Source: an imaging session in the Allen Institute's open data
# As a mouse grows drowsy, two depths of its visual cortex part ways

Eleven minutes into an hour of flashing photographs, this mouse stopped running. Its pupil shrank, and for the last forty minutes it drifted in and out of what looks like a doze. The pictures kept coming, so the same 590 excitatory neurons met the same eight scenes in every state from a sprint to apparent near-sleep.

The cortex did not dim evenly. Each time the mouse settled after rousing, the deeper cells lost nearly half their activity and stayed quiet. Cells about 100 µm above them, in the same patch of primary visual cortex, dipped and then became more active again as the pupil reached its smallest. That upper population also held nearly all of the fastest visual responses. Even in the drowsy spells, the cells together revealed which picture was on the screen seven times out of ten.

## The circuit and the experiment

Primary visual cortex (V1) receives the eye's signals through the thalamus and passes them to higher areas, including its neighbour, the lateromedial area (LM). Excitatory neurons carry these messages. How strongly they respond depends on local inhibition and on transmitters such as acetylcholine and noradrenaline, whose release varies with arousal.

Here the excitatory cells of an adult male mouse made the calcium indicator GCaMP6f and were imaged about 11 times a second in three fields. "Upper V1" held 287 cells at a nominal depth of 175 µm, and "lower V1" held 202 cells directly beneath, at 275 µm. LM contributed 101 cells, also at 275 µm. "Activity" below means the summed size of a cell's calcium events relative to its own average, so that every cell counts equally. Such events probably reflect bursts more than single spikes.

The mouse had been trained to lick when a repeating picture changed. On this day the spout was withdrawn and it only watched, seeing pictures it had met in just one earlier session. Each flash lasted 250 ms and was followed by 500 ms of grey. The picture changed 358 times, and 183 flashes were left out. Five minutes of grey screen came before and after, and a repeated 30-second film ended the session.

The standard results hold. Of the 590 cells, 88% followed the flashes or distinguished the pictures, and 73% did the latter. They did so sparsely: the typical selective cell produced an event on only 6% of flashes of its best picture. A changed picture drew more activity than a repeated one, by 21% in upper V1 and 39% in both deeper fields. The excess was gone within two flashes, as expected from adaptation to the repeated scene.

## Falling arousal quietens all three fields, but upper V1 rebounds

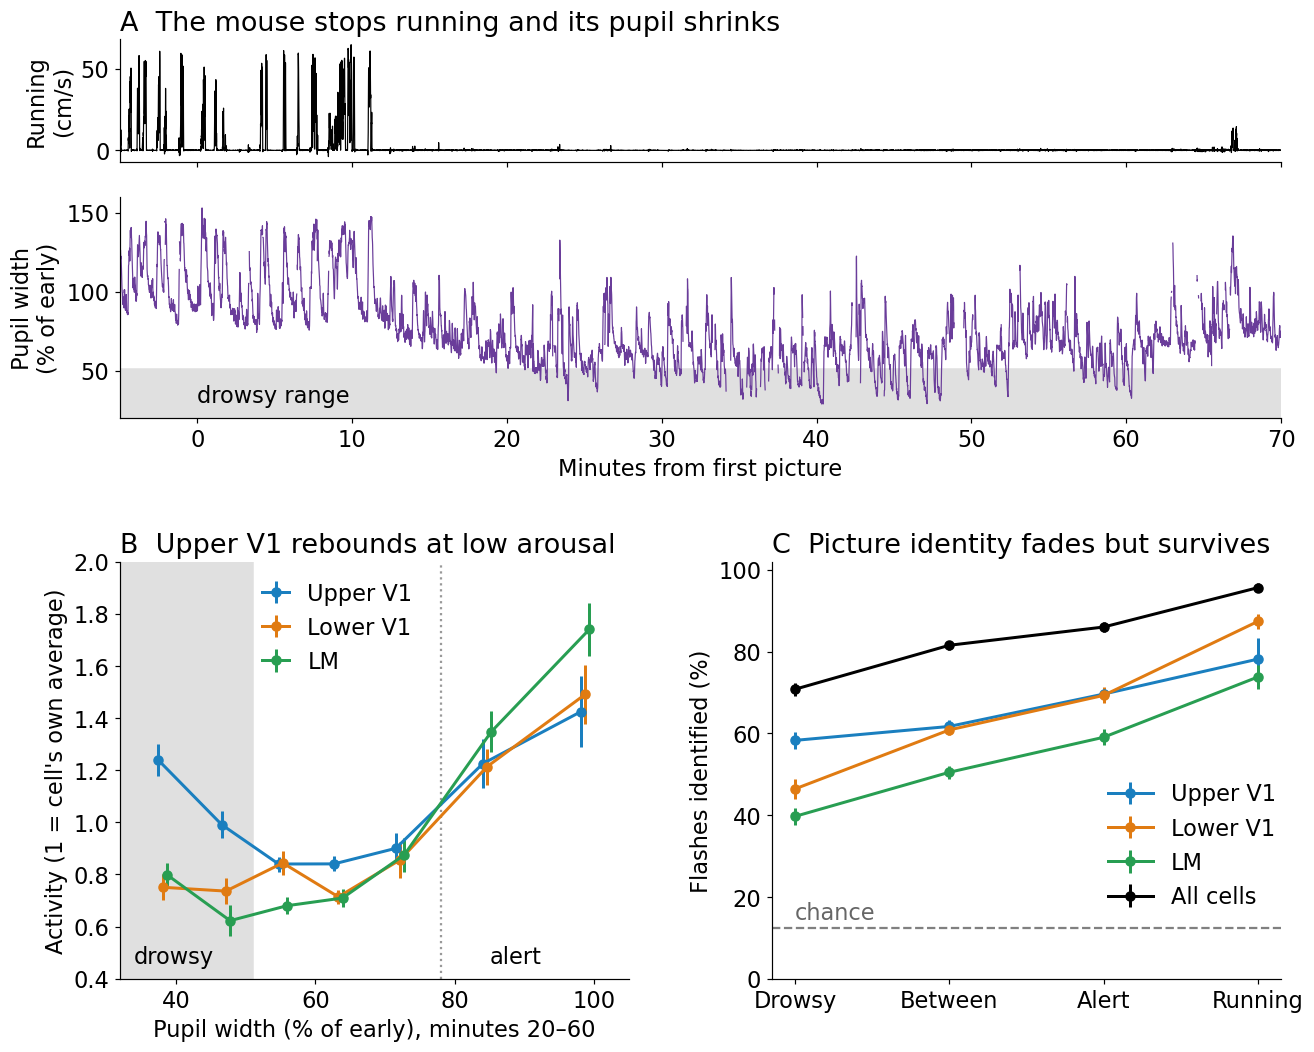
From minute 20 onward, the pupil's median width was 61% of its value in the opening eleven minutes. It repeatedly sank and sprang open, with a large dilation about every 28 seconds (panel A). These dilations were no more common near picture changes than at other times, which suggests that they arose from within. The eye opening also halved in area, but the lids narrowed in abrupt steps and barely followed the pupil, so this may have been a squint.

I call the motionless mouse "drowsy" when its pupil was below 51% of the early width and "alert" when it was above 78%. These states covered 636 and 1,192 flashes. Head-fixed mice often fall asleep during imaging, and do so with their eyes open (Turner and colleagues, eLife, 2020). No brain waves were recorded here, so sleep remains a guess.

In the last forty minutes, when the two states alternated, drowsy activity was below alert activity everywhere: by 15% in upper V1, 43% in lower V1 and 51% in LM. Most of the deeper fields' fall was complete by moderate pupil widths (panel B). Including the alert periods early in the hour, when all fields were quieter than in the brief late arousals, shrinks the deeper losses to 26% and 36% and puts upper V1 slightly above its alert level. The order of the fields is the same either way.

Upper V1 followed a U-shaped curve. It was quiet at moderate pupil widths, 59–78% of the early value. At the smallest pupils, below 43%, it was 44% more active than that (95% interval 29–61%). Neither deeper field showed a reliable rebound. The rise appeared in 18 of 20 separate spells of very small pupil, compared with 11 of 20 in lower V1 and 12 of 20 in LM. It came mainly from normally quiet cells, so the field's total activity rose by only about a quarter.

Individual cells took sides. Over those forty minutes, 22 upper V1 cells were reliably more active when drowsy and 53 when alert, where chance would give about seven each. In lower V1 the split was 10 to 56, and in LM it was 3 to 47. The fifth of upper cells that most favoured low arousal in one half of the trials were, in the other half, about 1.7 times as active when drowsy as when alert.

About three quarters of the rebound remained after allowing for elapsed time, gaze, eyelid opening and sideways brain movement. The brain did shift by about a micrometre as the pupil closed, and movement in depth could not be measured. The rebound also survived full subtraction of the glow from surrounding axons and dendrites. None appeared in the mere 21 seconds of drowsiness on a blank screen, so it may need visual input.

Electrical recordings in mouse V1 have shown that deep-layer neurons fire more in waking than in non-REM sleep (Senzai and colleagues, Neuron, 2019). This session fits that pattern only if the deeper fields reach layer 5, well below their nominal depth. My guess is that their cells depend on a steady excitation that arousal supplies. The rebounding upper cells may be released from inhibition, or driven by a thalamus that has begun to fire in bursts.

## The pictures still get through, less distinctly

The activity of all cells in the half second after a single flash identified the picture, on trials not used to learn the patterns, 96% of the time during running. The figure was about 88% when the mouse was alert and still, and 70% when it was drowsy (panel C above). Chance is 12.5%.

Upper V1 lost least, going from about 71% when alert to 59% when drowsy. Lower V1 fell from 70% to 47%, and LM from 58% to 39%. Among selective cells, the response to the best picture shrank by 21% in upper V1, 42% in lower V1 and 60% in LM, and by more when set against the late arousals alone. Between moderate pupil widths and drowsiness, upper cells responded no more to their best picture but became about 30% more active to the other seven. Their rebound was thus less selective activity.

The loss was reversible, which argues against a fading recording or simple habituation. When the mouse roused after minute 20, accuracy returned to 93%. Narrowed lids do not explain it either, because at similar eye openings accuracy was still 92% when alert and 70% when drowsy. The code also kept its form: patterns learned only from drowsy flashes identified 79% of flashes seen while running.

A large survey found that running improves visual coding, but detected no effect of pupil size in stationary mice, possibly for lack of trials (Christensen and Pillow, Nature Communications, 2022). This mouse's long descent exposes one. If upper V1 is the earliest of the three stages, a modestly weakened input could fail more often at each successive spike threshold, so that later stages lose more. A smaller pupil also admits less light, and that contribution cannot be separated here.

## The fastest responses belong to upper V1

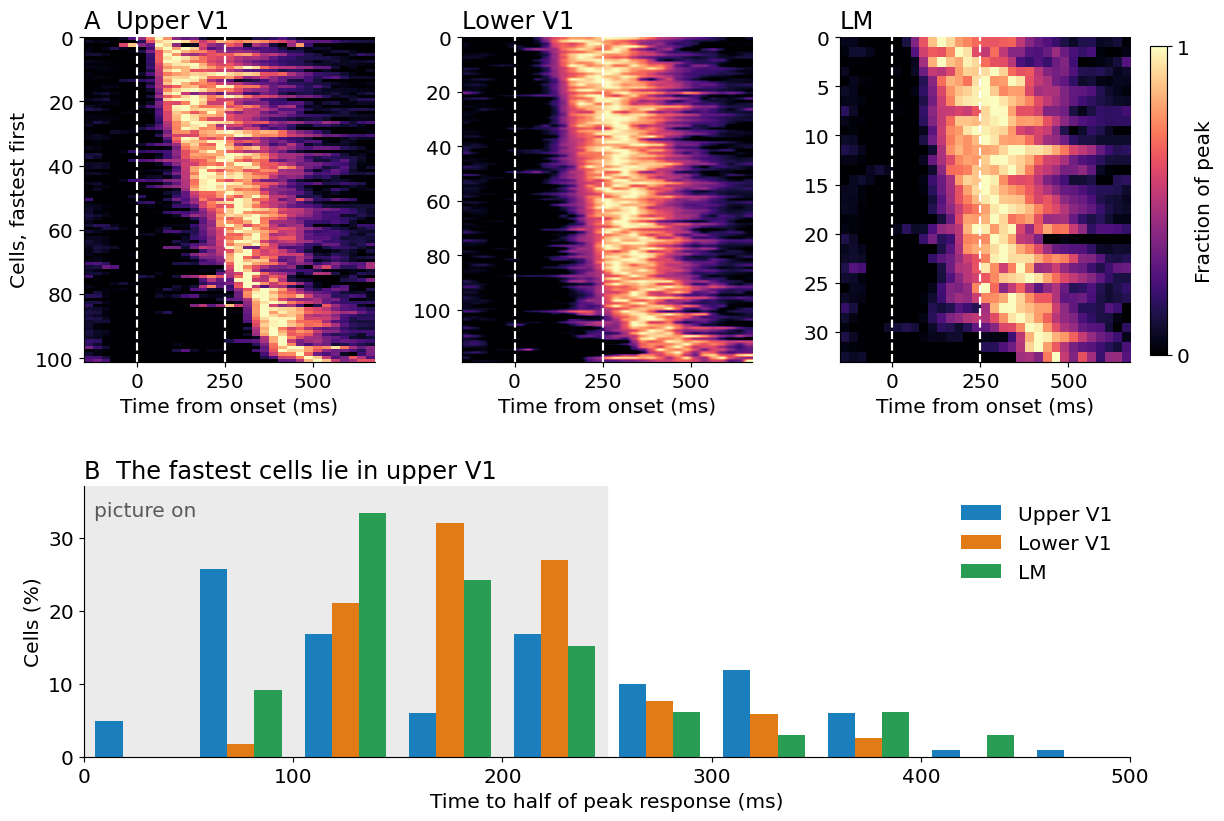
Each row in panel A is a strongly responding, selective cell viewing its best picture while the mouse was still. The dashed lines mark the start and end of the flash. In upper V1, 31 of 101 such cells reached half their peak within 100 ms, with a median of about 70 ms. Only 2 of 119 did so in lower V1, and 3 of 33 in LM. Lower V1 responded mostly in one later wave, with a median of about 190 ms.

Upper V1 was not uniformly early. Another 23 of its cells reached half their peak only after 280 ms, when the picture had already gone, as did about a tenth of the cells in lower V1. The upper field therefore marks both the arrival and the departure of a scene, while most cells beneath it build up during the flash.

The two V1 fields were scanned simultaneously, so the gap is not a clock error. Each cell kept its timing across separate halves of the trials (correlation 0.85). Large cells might brighten more slowly, but the difference held among small cells alone, 27 of 75 against 2 of 64. It also held after the surrounding glow was fully removed.

This order is unexpected. At face value, 175 µm lies in layer 2/3 and 275 µm lies nearer layer 4, the main recipient of thalamic input, which ought to lead. The cells' appearance offers a clue. Upper V1 was packed with small cell bodies, only 2% of them wider than 15 µm, compared with 16% in lower V1 and 36% in LM. Both deeper fields contained conspicuous large cells with thick dendrites.

My guess is that the fields lie deeper in the circuit than their labels suggest, with the upper one near the thalamic input and the lower ones approaching layer 5. That could explain both the upper cells' speed and their resistance to drowsiness. Reversed depth labels would also put the small, fast cells near layer 4, with the other two fields in layer 2/3. No histology is available to decide.

## Running recruits a third of the cells and prolongs the deeper responses

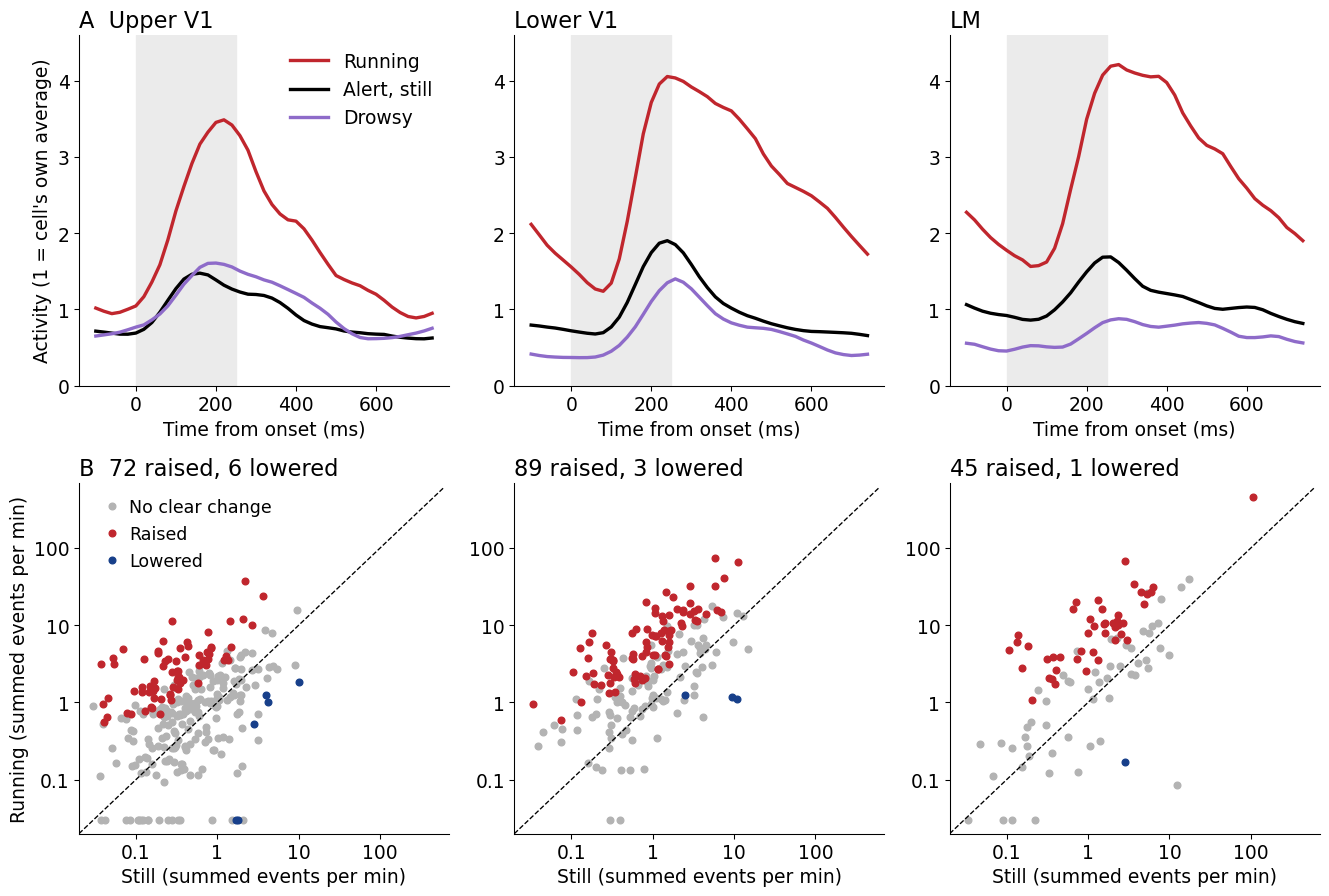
During running, which averaged 29 cm/s, activity was 2.4 times that of nearby still periods in upper V1, and 3.2 times in both deeper fields. In lower V1 and LM it stayed high far into the grey gap after each flash (panel A, where "alert" spans the whole hour).

The increase was uneven across cells (panel B, one dot per cell). Running reliably raised 25% of upper V1 cells, 44% of lower V1 cells and 45% of LM cells. On bouts not used to select them, such cells gained about fourfold. Only ten cells in all were reliably lowered, no more than chance, although suppression is hard to detect in cells so quiet.

Running seems to add something to arousal, but how much is unclear. At equally wide pupils, cells were two to two and a half times as active when the mouse ran as when it stood. Most of those still moments, however, came just after a run, while the sluggish pupil was still closing. Against still moments when a wide pupil was opening, the gain was only 1.3- to 1.7-fold. In V1, a cell's gain from running said almost nothing about its gain from quiet arousal (correlations of 0.08 and 0.05), though both measures are noisy. The two were modestly related in LM (0.28).

Running did not need pictures. On the opening grey screen it raised activity 2.4- to 3.8-fold. Shaking of the brain is an unlikely cause, since the increase was also large in the steadier half of the running trials. Its exact size is less certain. A simple count of calcium transients, ignoring their size, gave about a doubling in all three fields, and the mouse ran through only 206 flashes, all early in the hour.

A common explanation is disinhibition, in which one class of interneuron (VIP cells) silences another that restrains excitatory cells. That account is incomplete, because running can excite several inhibitory classes at once, and it barely affects excitatory cells in darkness (Pakan and colleagues, eLife, 2016). Here, as in that study, a lit but empty screen was enough. Running probably amplifies whatever input is present and helps local excitation outlast it.

## Most cells that answer a missing picture also prefer a blank screen

When a flash was omitted, the population as a whole gave no burst. For the first half second its activity was 20–30% lower than after a real picture. Later in the gap, upper V1 rose about 30% above its usual level for that moment. Twenty-six cells, 17 of them in upper V1, became more active in this late period, though only a dozen passed the strictest test. On omissions not used to select them, such cells were nearly three times as active as at the same moment after an ordinary flash. The typical one responded on just 4% of omissions.

These cells could be signalling a broken prediction, but a simpler reading fits most of them. Nineteen of the 26 (73%) were more active during the long grey periods than during the pictures, compared with 36% of other cells. The median omission cell was 2.9 times as active on grey. Each flash probably inhibits these neurons, and a missing flash lets them escape.

VIP interneurons in this task ramp up during omissions of familiar pictures (Garrett and colleagues, eLife, 2020), so disinhibition could add to that release. They were not recorded here, and these pictures were still fairly new to the mouse.

## Three unusual cells in LM

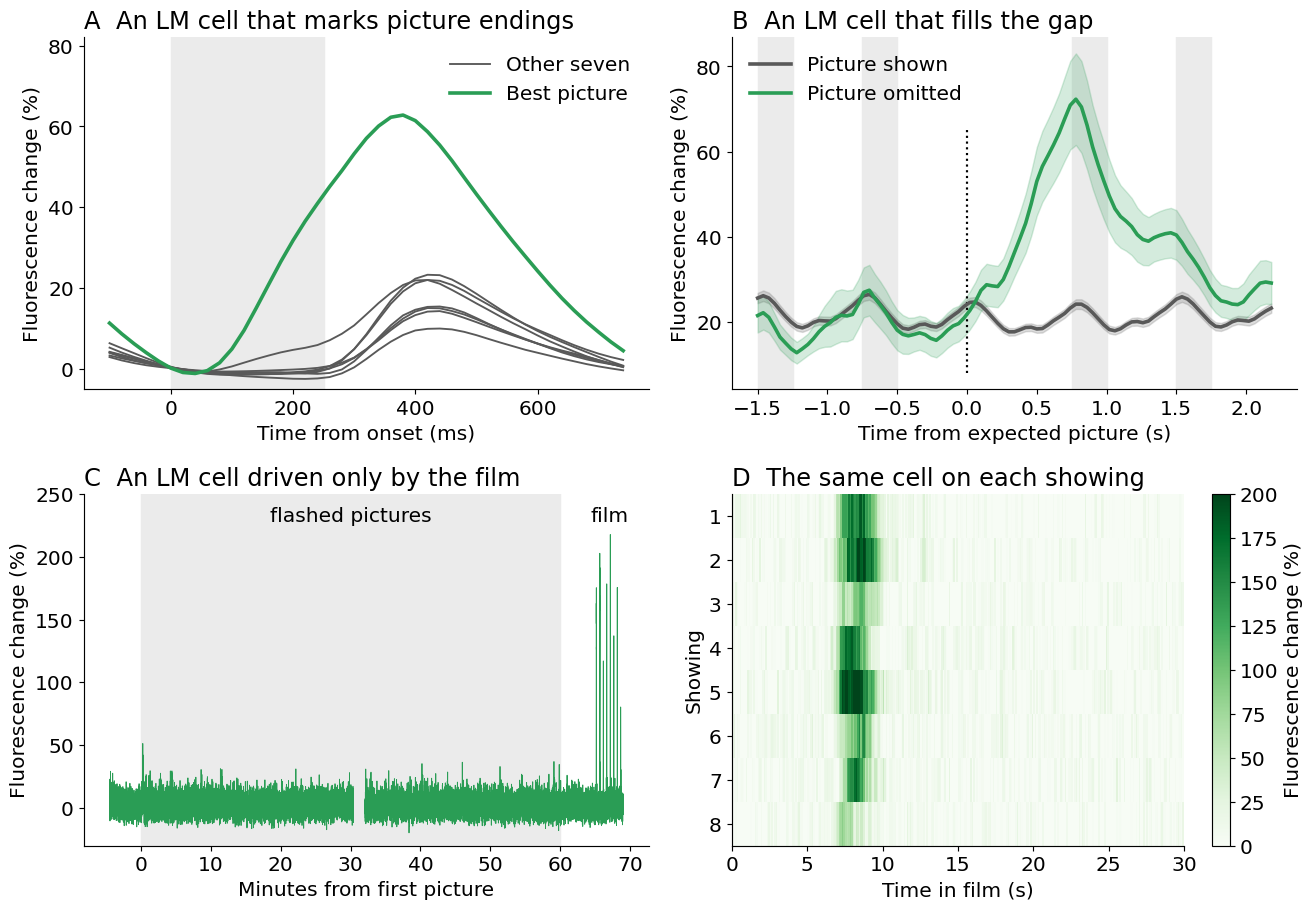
The most active LM neuron marked the ends of pictures (panel A). For seven of the eight scenes it rose mainly after the flash, reaching half its peak 80–110 ms after the picture vanished. The eighth scene drove it from onset, and far more strongly. It produced 30 events a minute during the pictures, against 1.6 for the median cell, yet fewer than one a minute on a blank screen. It stayed quiet when a flash was omitted, so it followed real endings and did not merely keep the rhythm. Its response was about six times larger during running than in drowsiness. Rebound from inhibition, combined with direct excitation by one scene, would produce this behaviour.

A second cell is the best exception to the simple account of omissions (panel B). Its fluorescence climbed through the gap until the next picture cut it off, and its activity reached five times the usual level. It produced an event on 24% of omissions, against 9% of ordinary cycles, but it had no preference for prolonged grey. The size of its response appeared to depend on which picture had been repeating. It could carry an expectation, or a slow rebound from that particular scene. The fixed flash rhythm cannot distinguish these.

A third cell passed the entire hour of pictures almost silent, with no detectable response to them. It then fired about eight seconds into the film on each of the eight showings examined (panels C and D). It was among the most extreme of a larger group: 35 cells across the three fields followed the film reliably and were over ten times as active in it as during the pictures. They probably need motion, or a feature absent from all eight photographs.

## Few cells respond to nothing

Only 52 cells (9%) showed no reliable relation to the flashes, to picture identity or to the film, and counting faint changes in fluorescence would halve that number. There were 33 in upper V1, 10 in lower V1 and 9 in LM. Another 20 would have joined them had the film not been shown.

These 52 cells were smaller than the rest and quieter, with 0.7 events a minute against 1.8, so some may simply have given too little signal. They were not inert. Running reliably raised 12 of them, and the median cell was about one and a half times as active on the blank screen as during the pictures, whereas other cells were about 40% less active there. Selecting cells that pictures fail to drive favours that contrast. Still, many are probably visual neurons whose trigger was never shown, and which the pictures mildly suppress. Neurons that never lit up would have been missed altogether, so the truly silent population is uncounted.

## What this session adds

In this mouse, no single gain described the state of visual cortex. Running and brief arousals lifted all three fields. Drowsiness weakened picture responses most in LM, less in lower V1 and least in upper V1, where less selective activity partly took their place. An average over the hour, or over the two depths, would hide that difference.

The evidence comes from one animal and one field at each location, so depth, area and local peculiarity cannot be fully separated. No neuron appeared to be counted in two fields. About 100 seconds around a uniform flicker, almost certainly instrumental, were set aside. Whether the mouse truly slept, and which layers these cells occupy, remain the two main open questions.

